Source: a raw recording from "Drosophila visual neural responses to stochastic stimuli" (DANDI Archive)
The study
The authors altered ion channel expression in single cell types of the fly's motion-detection circuit and imaged neurons during visual stimulation, to ask how the timing of excitatory and inhibitory inputs bears on the speed tuning of motion detection. Mi1 cells are excitatory medulla inputs to the direction-selective T4 cells.

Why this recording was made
It belongs to a set from flies with altered Mi1 neurons, either slowpoke (potassium channel) overexpression, as here, or expression of the sodium channel NaChBac. This is a living female Drosophila: two-photon imaging (930 nm) of Mi1 axons in the optic lobe with GCaMP6f, brighter when calcium rises. One grey fluorescence panel. 195 frames over 59.69 s, each averaging 4 raw frames (about 0.31 s), which blurs faster changes; times assume the stated 13 Hz (a header says 3 Hz, taken as an error). The clip is raw frames 3259-4038 of 11577, so 0 s is not the start of the recording. Stimuli in this clip are not stored; stripes or uniform flicker are probably stray light. Frames appear already motion-corrected, so black margins or jumps can occur. Fixed contrast, 1 px smoothing; no bleaching correction; scale not recorded; orientation may be rotated or mirrored.

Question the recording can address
Does fluorescence in the Mi1 axons change during the clip, and if so where, when, and together or separately across the field?

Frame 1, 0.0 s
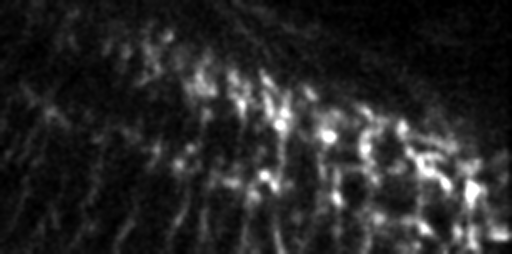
Mi1 neurons carry brightness-increase (ON) signals through the medulla, with one cell per visual column, so their parallel processes form a map of visual space. From other work, light reduces glutamate release from lamina L1 cells, which lifts inhibition from Mi1. Mi1 depolarises, largely in a graded way, calcium enters, and its acetylcholine excites T4 dendrites in layer M10. T4 compares this input with differently timed excitation and inhibition to extract motion direction. Here Mi1 also overexpresses slowpoke, a calcium-activated potassium channel that should oppose depolarisation and may shorten or shrink responses, which would test how Mi1 timing bears on T4 speed tuning.

The cells show this columnar plan: thin neurites run side by side and link two tiers of branched, swollen arbors, where synapses probably concentrate. The tiers may be two of the layers Mi1 normally innervates (M1, M5, M9–10), but the frame does not settle which. GCaMP6f is brightest in the varicosities and dimmer along the shafts, and columns toward one end of the row are much fainter. A single frame cannot separate resting calcium from activity, since indicator level, neurite volume and focal depth also set brightness. This is therefore a baseline: the test is whether arbors brighten later, singly or together.

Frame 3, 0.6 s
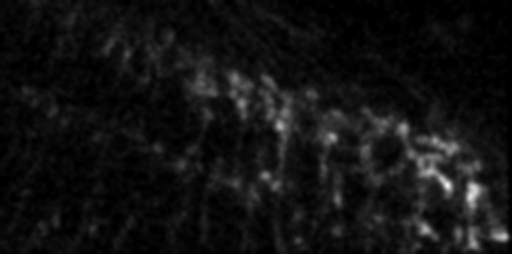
Calcium is probably falling across the whole Mi1 array: GCaMP6f dims in two steps over 0.6 s, in both arbor tiers and the connecting shafts of nearly every column. That breadth fits many columns losing excitatory drive together, as after a widespread light decrement, though the stimulus is unknown. As the membrane repolarises, calcium channels would close and pumps and buffers clear the calcium; in other neurons GCaMP6f decays over a few tenths of a second, so the speed is plausible. Slowpoke could hasten repolarisation, but there is no control here to show it.

Columns at the brighter end keep more signal, perhaps because they respond later or carry more indicator; saturation at the start also hides part of their fall. A focus shift cannot be excluded so soon, but a cross-link between columns loses about 70% of its signal, the same share as the varicosities of the nearby ring, as shared calcium loss would predict. The first frame was therefore probably not a resting baseline, as I called it; recovery in the same varicosities would favour calcium.

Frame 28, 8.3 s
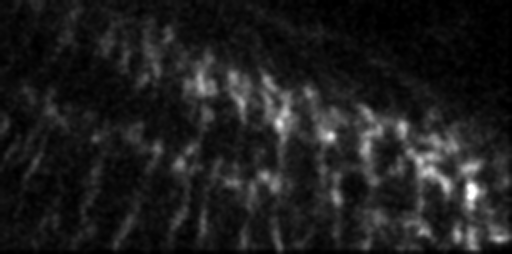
Calcium in the Mi1 array has fallen to a trough and then returned in nearly all visible columns. GCaMP6f keeps fading to about 3–4 s and stays low until nearly 5 s; both arbor tiers and their shafts then brighten abruptly, mostly within 0.3 s around 5 s, and stay raised through 8.3 s. The same varicosities return, which favours calcium over the focus shift I raised. Thin fibres outside the array rise in step, so they probably carry the indicator too or collect out-of-focus light from it; the darkest tissue beyond them barely changes, which argues against stray light. Columns at the brighter end did fall too, only later, so they were not exempt from the loss of drive.

A shared rise would fit a broad light increment relieving L1's inhibition of many Mi1 cells at once, though the stimulus is unknown. In other work, Mi1 answers a 5 s full-field flash with a transient that settles to a sustained plateau within 2 s (PMC6845231), so maintained light could hold this plateau without renewed drive. Slowpoke evidently does not abolish these signals. Shafts at the fainter end gain further by 8.3 s, perhaps a later response or slight tissue movement.

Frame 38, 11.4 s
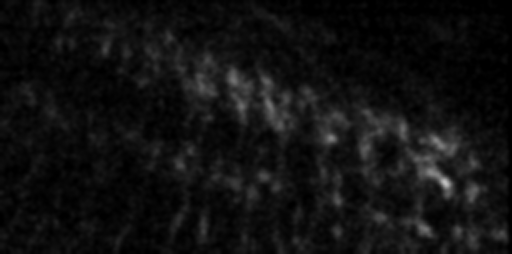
Calcium in the Mi1 array is falling again, ending a plateau that lasted from about 5 to 10 s. GCaMP6f peaks slightly higher near 8.9 s and is still high at 9.8 s; both arbor tiers and the shafts then dim to a low by 10.8 s and stay there at 11.4 s. Because the same varicosities have now lost, regained and lost signal, shared changes in visual drive remain the likeliest cause, perhaps another light decrement removing excitation.

The loss is not simultaneous. By 10.2 s the fainter-end shafts and the outermost brighter-end varicosity have lost about half of their rise, while most central arbors hold nearly all of theirs and collapse by 10.5 s. The shafts also led the first fall. Thin shafts may lose calcium faster than the arbors, or the columns may lose drive in sequence. The last part of the decline takes over a second, slower than GCaMP6f alone would need, so calcium is probably cleared slowly or drive wanes gradually. One bent neurite keeps more signal than its neighbouring varicosity, through slower clearance, more indicator or slight focal drift.

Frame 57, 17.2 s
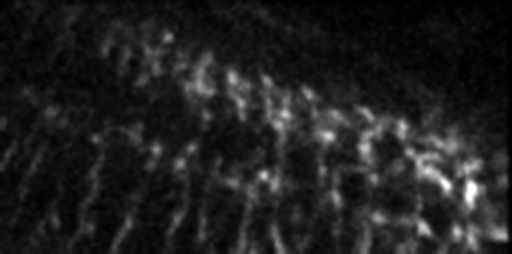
Calcium in the Mi1 array has bottomed out and risen again, completing a second cycle. GCaMP6f keeps dimming after 11.4 s to a floor around 13–14 s, so the low I described at 10.8–11.4 s was only partway down. Both arbor tiers then brighten in the same varicosities, slightly from 14.8 s and strongly at 15.7–16.0 s, sag together at 16.6–16.9 s, and are strong again at 17.2 s. The sag could be a brief lapse in drive or a small focus change.

The recovery is staggered. Shafts at the fainter end are clear by 15.4 s while the arbors above them remain dim. At the brighter end, one varicosity overtakes the bent neurite that outlasted it during the fall. Leading in both directions suggests a timing offset between columns or compartments, more than slow clearance or extra indicator. Thin shafts could also change calcium faster, or come slightly better into focus.

This rise follows the last by roughly 10 s, so the drive may be slow and periodic, perhaps a drifting or modulated stimulus, though two cycles cannot establish a rhythm.

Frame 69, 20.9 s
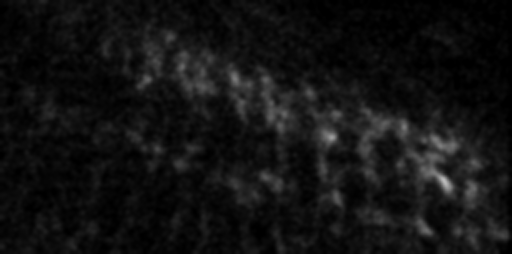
Calcium in the Mi1 array holds a second plateau, with peaks near 18.2 and 19.7 s, and then falls steeply for the third time. This decline begins roughly 10 s after the last one, which strengthens the case for slow, repeating drive. Its source remains unknown.

The loss begins at 20.0 s but proceeds at different speeds. By 20.3 s, GCaMP6f has dropped in the fainter-end arbors and shafts and in the outermost brighter-end varicosity, while the central columns still hold most of theirs. Those follow by 20.9 s, and the bent neurite again outlasts the varicosity beside it. The fastest sites lose most of their rise within about 0.6 s, which favours an abrupt loss of drive followed by local differences in timing or clearance over the gradual waning I allowed earlier. The early drop at both ends also argues against a simple fainter-to-brighter sweep.

The offsets may reflect columns viewing different parts of the stimulus, or compartments that clear calcium at different rates. During the plateau, fainter-end shafts dim and recover unevenly, probably partly through small focal shifts.

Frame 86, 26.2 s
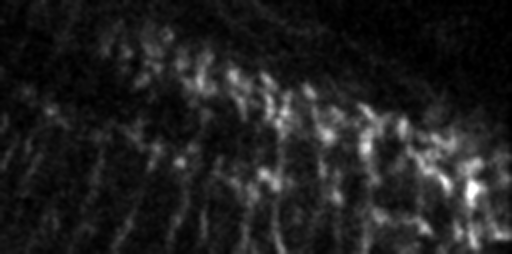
Calcium in the Mi1 array reaches a third floor near 24 s, then recovers in both tiers by 26.2 s. Rises now recur about every 10 s, so slow repeating drive looks more likely, though its source is unknown.

The columns do not all fall together. From about 21.2 s to 22.8 s, a group of fainter-end arbors brightens in the upper tier, along with a lower-tier varicosity nearby, while central and brighter-end arbors keep dimming. At 22.5 s the core of the group is about twice as bright as at 20.9 s and brighter than at the 19.7 s peak; it is back near its floor by 23.7 s. Signal returning in both tiers at once probably reports extra calcium in a few columns, perhaps from a different part of the stimulus or from spontaneous activity. Their shafts stay dark, so a local tilt in focus is not excluded.

Recovery repeats the earlier order: fainter-end shafts and the outermost brighter-end varicosity lead at 25.2 s, the varicosity overtaking the bent neurite. Such reproducibility favours real timing differences. Faint fibres outside the array are visible again at 26.2 s, following the same rhythm.

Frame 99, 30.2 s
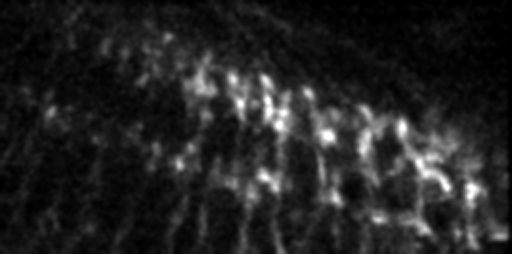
Calcium in the Mi1 array holds a third plateau, climbs to a late maximum and is beginning its fourth fall. GCaMP6f sags slightly in the central columns around 27.1–27.4 s, then builds in both tiers to a broad maximum at 28.3–29.8 s, sharpest in a few compact varicosities. The first two plateaus also rose toward their end, so Mi1 does not adapt steadily after an initial step. In other work, Mi1 calcium peaks early in a 5 s flash and decays to a plateau (PMC6845231); here drive may strengthen through the cycle or calcium may build up slowly. Slowpoke overexpression could contribute, but there is no control.

By 30.2 s the fainter-end shafts and arbors and the outermost brighter-end varicosity have lost signal, while the central varicosities and bent neurite stay bright. This repeats the 20.3 s pattern about 10 s later, strengthening the case for a recurring sequence with offsets between columns or compartments. The array keeps nearly the same pattern of neurites from plateau to plateau, so a gross change of focus is unlikely, although small shifts may still alter some outlines.

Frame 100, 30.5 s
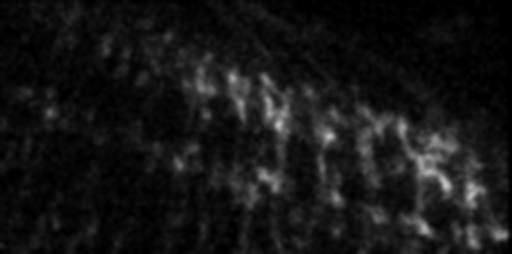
Calcium in the central Mi1 columns is now collapsing, carrying the fourth fall across most of the array. Within one 0.3 s step, GCaMP6f loses roughly half of its signal in the central varicosities of both tiers, and the remaining fainter-end shafts almost vanish. The central columns also followed the fainter end at 20.9 s, so the sequence recurs after about 10 s.

The loss is uneven: fine arbors around the bent neurite lose only about a fifth, and the neurite itself keeps much of its signal. That argues against a uniform drop in illumination and fits drive ending later there, slower clearance, or signal that depends little on the drive.

In other neurons, GCaMP6f can decay about this fast, so calcium alone could explain the drop if drive stopped abruptly. A slanted process joining two neighbouring neurites stands out as the compact central varicosities fade, but it also loses about half of its signal, so it need not have moved into focus. With 0.3 s frames and no control, the speed should still not be read as Mi1's repolarisation rate or a slowpoke effect.

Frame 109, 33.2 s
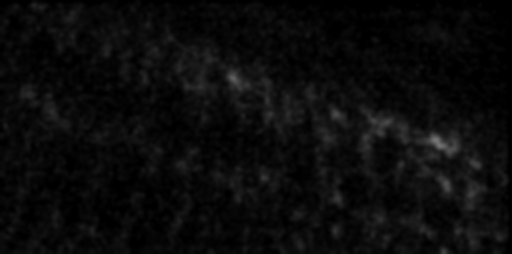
Calcium in the Mi1 array is draining toward its fourth floor, with both tiers and nearly all shafts now dim. The loss is stepped: GCaMP6f pauses at 30.8 s, when the bent neurite even brightens slightly, drops broadly by 31.4 s, then tails off. That pause and tail mean the collapse at 30.5 s was not one abrupt loss. Drive probably ends at different times across columns, or pumps clear the remaining calcium at different rates.

The last sites to hold signal change over. The bent neurite stands out until about 32.0 s, then fades, while the fine arbor on its outer side holds and outshines it by 33.2 s. A central upper-tier varicosity also persists after about 32.3 s as its neighbours dim. These sites may have higher resting calcium, more indicator or longer drive. The arbor looks narrower mainly because the signal around it has drained away, leaving a ridge that changes little.

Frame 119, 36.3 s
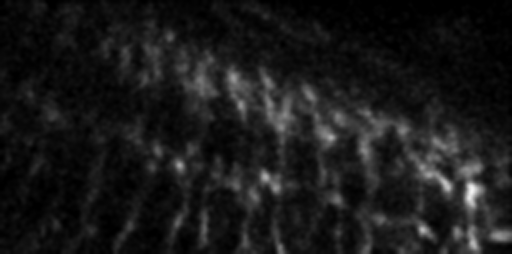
Calcium in the Mi1 array sits at its fourth floor until about 34.8 s, then climbs steeply, roughly 10 s after the previous recovery, as expected if slow drive repeats. By 35.4 s, GCaMP6f has risen in both tiers, many shafts and a cross-link between columns. The outermost brighter-end varicosity again overtakes the bent neurite, but the central columns have risen too, so the fainter-end lead I described is not evident this time. The fainter-end upper arbors and shafts instead strengthen further by 36.3 s.

A shared dip at 35.7 s interrupts the climb, perhaps a brief lapse in drive or a small focus change. The fine outer arbor, brightest at the floor, gains little while its neighbours multiply their signal. It therefore probably has high resting calcium or more indicator and is weakly driven, making longer drive less likely. Fibres outside the array strengthen with this rise, as neurites carrying the indicator would, so their return does not by itself show movement.

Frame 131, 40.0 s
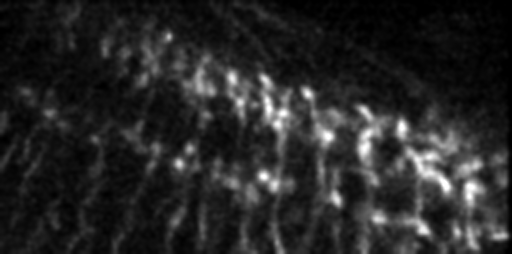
Calcium in the Mi1 array holds its fourth plateau and reaches its strongest signal of the interval at 40.0 s, about 10 s after the last late maximum. GCaMP6f is then brightest in the compact central varicosities, the cross-link and the bent neurite.

The plateau is not steady: both tiers and most shafts dim together around 37.5 and 39.4 s and recover each time within about 0.6 s. The dip at 35.7 s was probably the same kind of fluctuation. Fast shared changes in drive could produce it, but brief focus shifts are equally plausible, because these dips last only one or two frames, and the final peak may be partly such an upswing.

The outermost brighter-end varicosity behaves differently. It peaks at 36.9 s and is weaker by 40.0 s, when the bent neurite overtakes it. That site therefore probably runs ahead of its neighbours, in keeping with its early rises and falls. Fainter-end shafts remain visible, so their fall has not begun.

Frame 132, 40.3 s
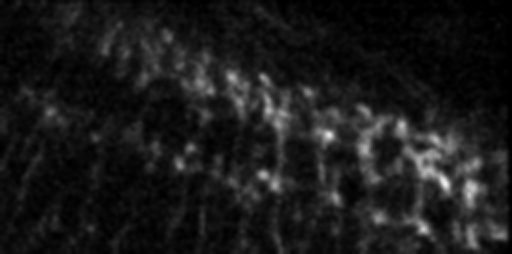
Calcium in the Mi1 array is probably starting its fifth fall, on time if the drive repeats every 10 s or so, although one 0.3 s step could also be another shared dip like those at 37.5 and 39.4 s. GCaMP6f drops in both tiers: central varicosities lose about a third to two-fifths of their signal, the cross-link fades, and several of the nearer fainter-end shafts lose well over half.

The order resembles the falls at 20.3 and 30.2 s, but with a shorter lag. The shafts are again furthest along, with less than half of their rise left, while the central columns have already begun to fall and several fainter-end upper arbors still hold much of their signal. Shafts therefore tend to lead even when the arbors above them do not, which points to faster calcium changes in thin neurites as well as to differences between columns. The bent neurite again retains signal.

Along one central process, the outer swelling and shaft fade while the varicosity between them stays bright. Saturation at 40.0 s may hide part of its loss, or its calcium may clear more slowly. With one frame per 0.3 s, this speed is not a clean measure of repolarisation.

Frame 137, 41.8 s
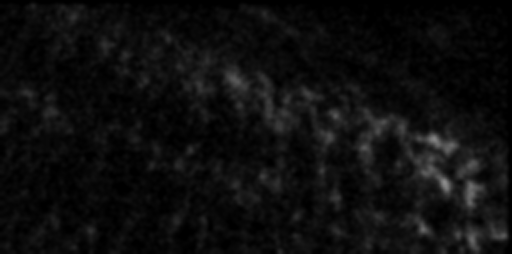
Calcium in the Mi1 array keeps falling through 41.8 s, so the drop at 40.3 s was the start of the fifth fall and not another brief dip. This keeps to the roughly 10 s cycle and probably reflects drive being withdrawn from many columns. GCaMP6f drops broadly by 40.6 s and then declines more slowly. Fainter-end shafts and the lower tier nearly vanish, leaving signal mainly in upper-tier arbors at the brighter end and one central varicosity.

The survivors repeat the previous fall: the bent neurite stays prominent until about 41.2 s, then fades until the fine arbor on its outer side matches it. The same sites therefore probably have high resting calcium or more indicator, as I suggested for that arbor.

The decline is uneven. At 41.2 s varicosities around the ring of neurites brighten while the outermost one blurs; by 41.5 s this reverses. Such opposite, brief changes fit a tilt in focus better than calcium.

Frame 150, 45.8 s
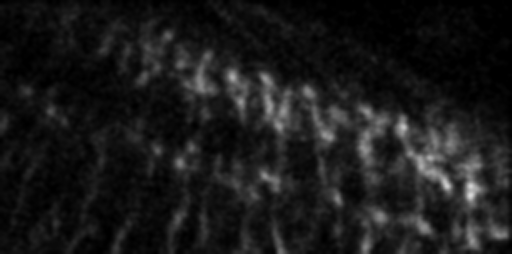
Calcium in the Mi1 array sits at its fifth floor from about 42.5 to 44.9 s, then climbs steeply, again roughly 10 s after the last recovery. The drive probably returns to many columns within about a second: GCaMP6f rises in both tiers by 45.2 s and strongly by 45.5 s. Many fainter-end shafts are already distinct at 45.2 s and gain little after 45.5 s, while the upper arbors keep strengthening, so the shaft lead missing from the previous rise has returned. The outermost brighter-end varicosity catches the bent neurite at 45.2 s and slightly exceeds it by 45.8 s.

The fine outer arbor, among the brightest sites at the floor, seems to give way to diffuse patches as its neighbours brighten. Its narrow ridge is still there, about as far above its surround as before, but signal rising around it makes it less obvious. That fits a weakly driven arbor among more responsive ones, with high resting calcium or more indicator, and does not require it to leave the focal plane. Fibres outside the array again strengthen with the rise, as they would if they carry the indicator.

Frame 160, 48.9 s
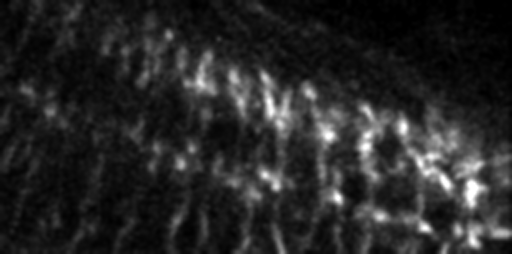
Calcium in the Mi1 array builds through its fifth plateau toward a late maximum, as it did before the earlier falls. GCaMP6f climbs from about 46.5 s, is interrupted by a one-frame dip at 47.7 s, and is strongest at 48.9 s, with clear gains in compact central varicosities of both tiers, in the cross-link and in the diffuse arbor beside them. Drive probably grows through the plateau, or calcium accumulates. The dip is shared by both tiers and the shafts and reverses within 0.3 s, so it could be a brief lapse in drive or a small focus shift.

The build-up is uneven. Upper arbors at the fainter end brighten too, but several fainter-end shafts stay roughly level from 46.8 to 48.9 s, having reached their plateau early. That suits shafts whose calcium follows the drive faster than the arbors, so a uniform increase in illumination is unlikely. The outermost brighter-end varicosity also keeps strengthening, so the early peak I saw last cycle is not repeated so far.

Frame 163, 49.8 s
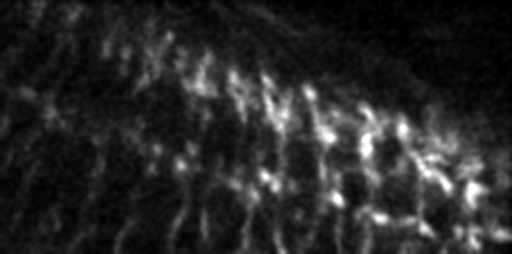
Calcium in the central Mi1 columns is at or near its late plateau maximum, about 10 s after the peak at 40.0 s, so the slow cycle continues and the fifth plateau has not yet ended. GCaMP6f dips in both tiers and most shafts at 49.2 s, then returns within 0.3 s. By 49.8 s the compact central varicosities, the cross-link and the bent neurite are as bright as before the dip or slightly brighter.

The dip resembles those at 37.5, 39.4 and 47.7 s, and a brief loss of drive could produce it. However, some fibres outside the array hold or gain signal while Mi1 dims, and a two-lobed central varicosity blurs into one, so a focus shift is probably the likelier cause.

Fainter-end shafts regain definition at 49.5 s and the furthest partly lose it by 49.8 s, so they fluctuate while the centre stays high. The outermost brighter-end varicosity recovers too but gains little, while its central neighbours strengthen.

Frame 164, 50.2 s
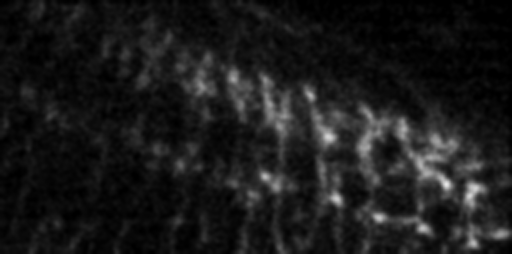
Calcium in the Mi1 array is probably starting its sixth fall, about 10 s after the one at 40.3 s, although a single step cannot yet exclude another brief dip. If drive is being withdrawn, it is again lost broadly: GCaMP6f drops in both tiers, and many fainter-end shafts nearly vanish, losing about four-fifths of their rise while most arbors keep half or more. The shafts therefore lead again, by less than a frame or so, and the central varicosities are among the slowest. Some central shafts and the tip of the bent neurite also keep more signal.

The loss is selective. The fine arbor outside the bent neurite loses only about a quarter of its signal and becomes easier to see as its surroundings dim, as a weakly driven arbor should. The thin middle of the cross-link also persists. These structures stand out because their neighbours fade, so they do not by themselves show tissue movement. Calcium loss is probably the main change, but its speed cannot be resolved within one 0.3 s step.

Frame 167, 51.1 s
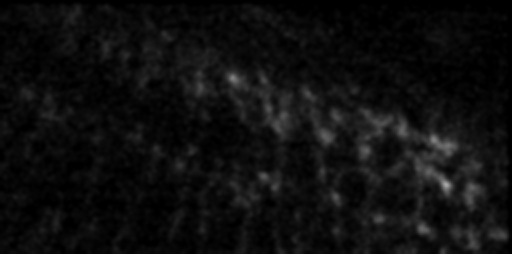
Calcium in the Mi1 array keeps draining through 51.1 s without recovering, so the drop at 50.2 s was the start of the sixth fall and not another brief dip. Drive is probably still withdrawn from many columns, keeping to the roughly 10 s cycle, while pumps clear the remaining calcium. GCaMP6f dims progressively in both tiers. The lower tier, cross-link and most shafts are nearly lost, and the outermost varicosity, which has lost about two-thirds of its rise by 50.5 s, fades with them.

The late survivors are familiar: the bent neurite's tip, the fine arbor outside it, and one compact upper-tier varicosity toward the fainter end. The bent neurite's own shaft fades while its tip persists, so retention belongs to particular sites more than whole cells, perhaps through higher resting calcium or more indicator.

The slanted process between two neighbouring neurites stands out at 50.5 s, as it did during the 30.5 s fall, but it too is dimming, only more slowly than what surrounds it. A forked arbor nearby changes outline, so small focal shifts may add to the calcium loss without explaining it.

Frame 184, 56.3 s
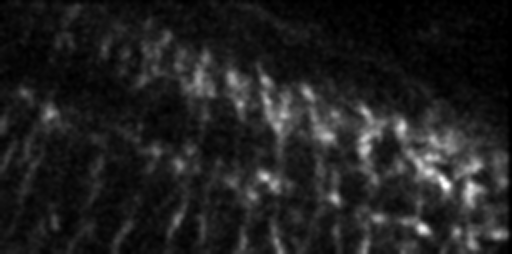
Calcium in the Mi1 array drains to its sixth floor at about 53.2–54.8 s, then climbs again, roughly 10 s after the previous recovery. Drive probably returns broadly: GCaMP6f rises in both tiers by 55.4 s and strongly by 56.3 s, when the compact varicosities and the cross-link stand out again.

The order differs in part from the last rise. The better-lit shafts lead again at 55.1 s, but those furthest toward the fainter end become distinct only by 56.3 s, after the upper arbors. The outermost brighter-end varicosity roughly matches the bent neurite at 55.4 s, but the neurite's tip is brighter by 56.3 s. The varicosity's lead is therefore not a fixed property, whereas an early rise in many shafts recurs.

The fine outer arbor, brightest at the floor, is again submerged as its more strongly driven neighbours rise, and fibres outside the array strengthen with them. The furthest shafts also surfaced faintly at 52.9 s while most arbors dimmed, which could be a small local focus change. Such shifts may affect which sites seem to lead, but they do not account for the shared rise.

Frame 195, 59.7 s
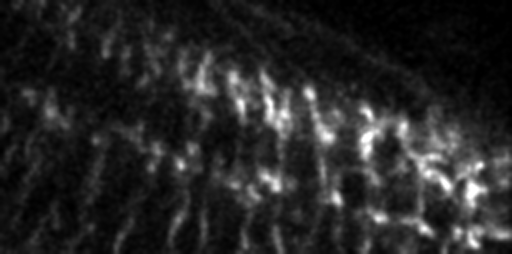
Calcium in the Mi1 array holds its sixth plateau and, as the clip ends, is again near a late maximum, about 10 s after the one at 49.8 s; no seventh fall is visible. GCaMP6f strengthens in both tiers by 56.9–57.5 s, sags modestly around 57.8–58.2 s, then recovers by 59.7 s. The whole clip thus alternates about 5 s of low and 5 s of high calcium. Periodic drive shared by many columns is the likeliest explanation: other work records Mi1 during alternating 5 s bright and dark full-field flashes (PMC6845231), and a similar stimulus would fit. Slowpoke-overexpressing axons still produce repeated calcium rises.

The peak is not uniform. One central upper-tier varicosity is most compact at 56.9–57.5 s, whereas by 59.7 s its process forms a nearly continuous line through both tiers. The furthest fainter-end shafts stay weaker than nearby arbors, and the outermost brighter-end varicosity again exceeds the bent neurite. Small focus changes may contribute to such details, but the same neurites return in nearly the same pattern every cycle, so they are unlikely to cause the cycle. Without stimulus timing or a calcium-independent reference, this remains an inference, and slowpoke's effect cannot be judged without controls.

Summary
Each Mi1 neuron carries brightness-increase signals through one visual column. In other work, light relieves L1's inhibition, Mi1 depolarises, calcium enters and Mi1 excites T4. GCaMP6f here reports calcium in two tiers of arbors and their connecting shafts. Mi1 also overexpresses slowpoke, which should oppose depolarisation.

The array begins bright and dims within 0.6 s. It then repeats a regular cycle of about 5 s low and 5 s high: rises begin near 5, 15, 25, 35, 45 and 55 s, and falls near 0, 10, 20, 30, 40 and 50 s. Signal across the field roughly triples, and four- to fivefold in compact varicosities. A stimulus repeating every 10 s is the likeliest cause, probably acting on many columns. Two other flies in the dataset, one with slowpoke and one with NaChBac, show a 10 s rhythm at nearly the same time after recording start, as a programmed stimulus would produce. Mi1 has been studied with 5 s bright and dark flashes (PMC6845231). Tissue movement is unlikely to make the cycle: the same neurites return in nearly the same pattern, with no matching sideways shift. Small focus changes may add to brief dips and local differences. Slowpoke does not abolish the signals, but its effect cannot be judged without controls.

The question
Yes. Fluorescence changes in both tiers and most shafts and columns: compare the bright frames at 0.0, 48.9 and 59.7 s with the floor at 24 or 54 s. The changes are mostly shared and recur every 10 s. Within each fall, many fainter-end shafts lead and the bent neurite is late, with lags of about 0.2–0.5 s in most cycles, close to one frame. Shafts also lead most rises. At 21.2–22.8 s a small group of fainter-end arbors in both tiers brightens alone, passing its 19.7 s peak. The main change is probably calcium, though stimulus timing and a calcium-independent reference are absent and saturation hides some peaks.

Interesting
1. Calcium usually climbs through each plateau, whereas in other work Mi1 peaks early in a 5 s flash and decays to a plateau within 2 s (PMC6845231). Drive may strengthen, calcium may accumulate, or slowpoke may blunt the early peak. Confidence in the pattern is fairly high, in its cause low. Aligned stimulus records and flies without slowpoke overexpression would test this.

2. Many shafts lead the arbors in nearly every rise and fall. Thin neurites may exchange calcium faster, or columns may see the stimulus at different times. Confidence in the order is moderate, because the lags approach the frame time; in its cause, low. Faster imaging with mapped receptive fields would separate these.

3. The bent neurite's tip keeps signal after neighbouring varicosities fade, and the fine arbor beside it changes only about twofold. The tip may clear calcium slowly; the arbor may be weakly driven, with high resting calcium or more indicator. Confidence is fairly high that these sites differ, low about why. Ratiometric imaging during brief flashes would test it.

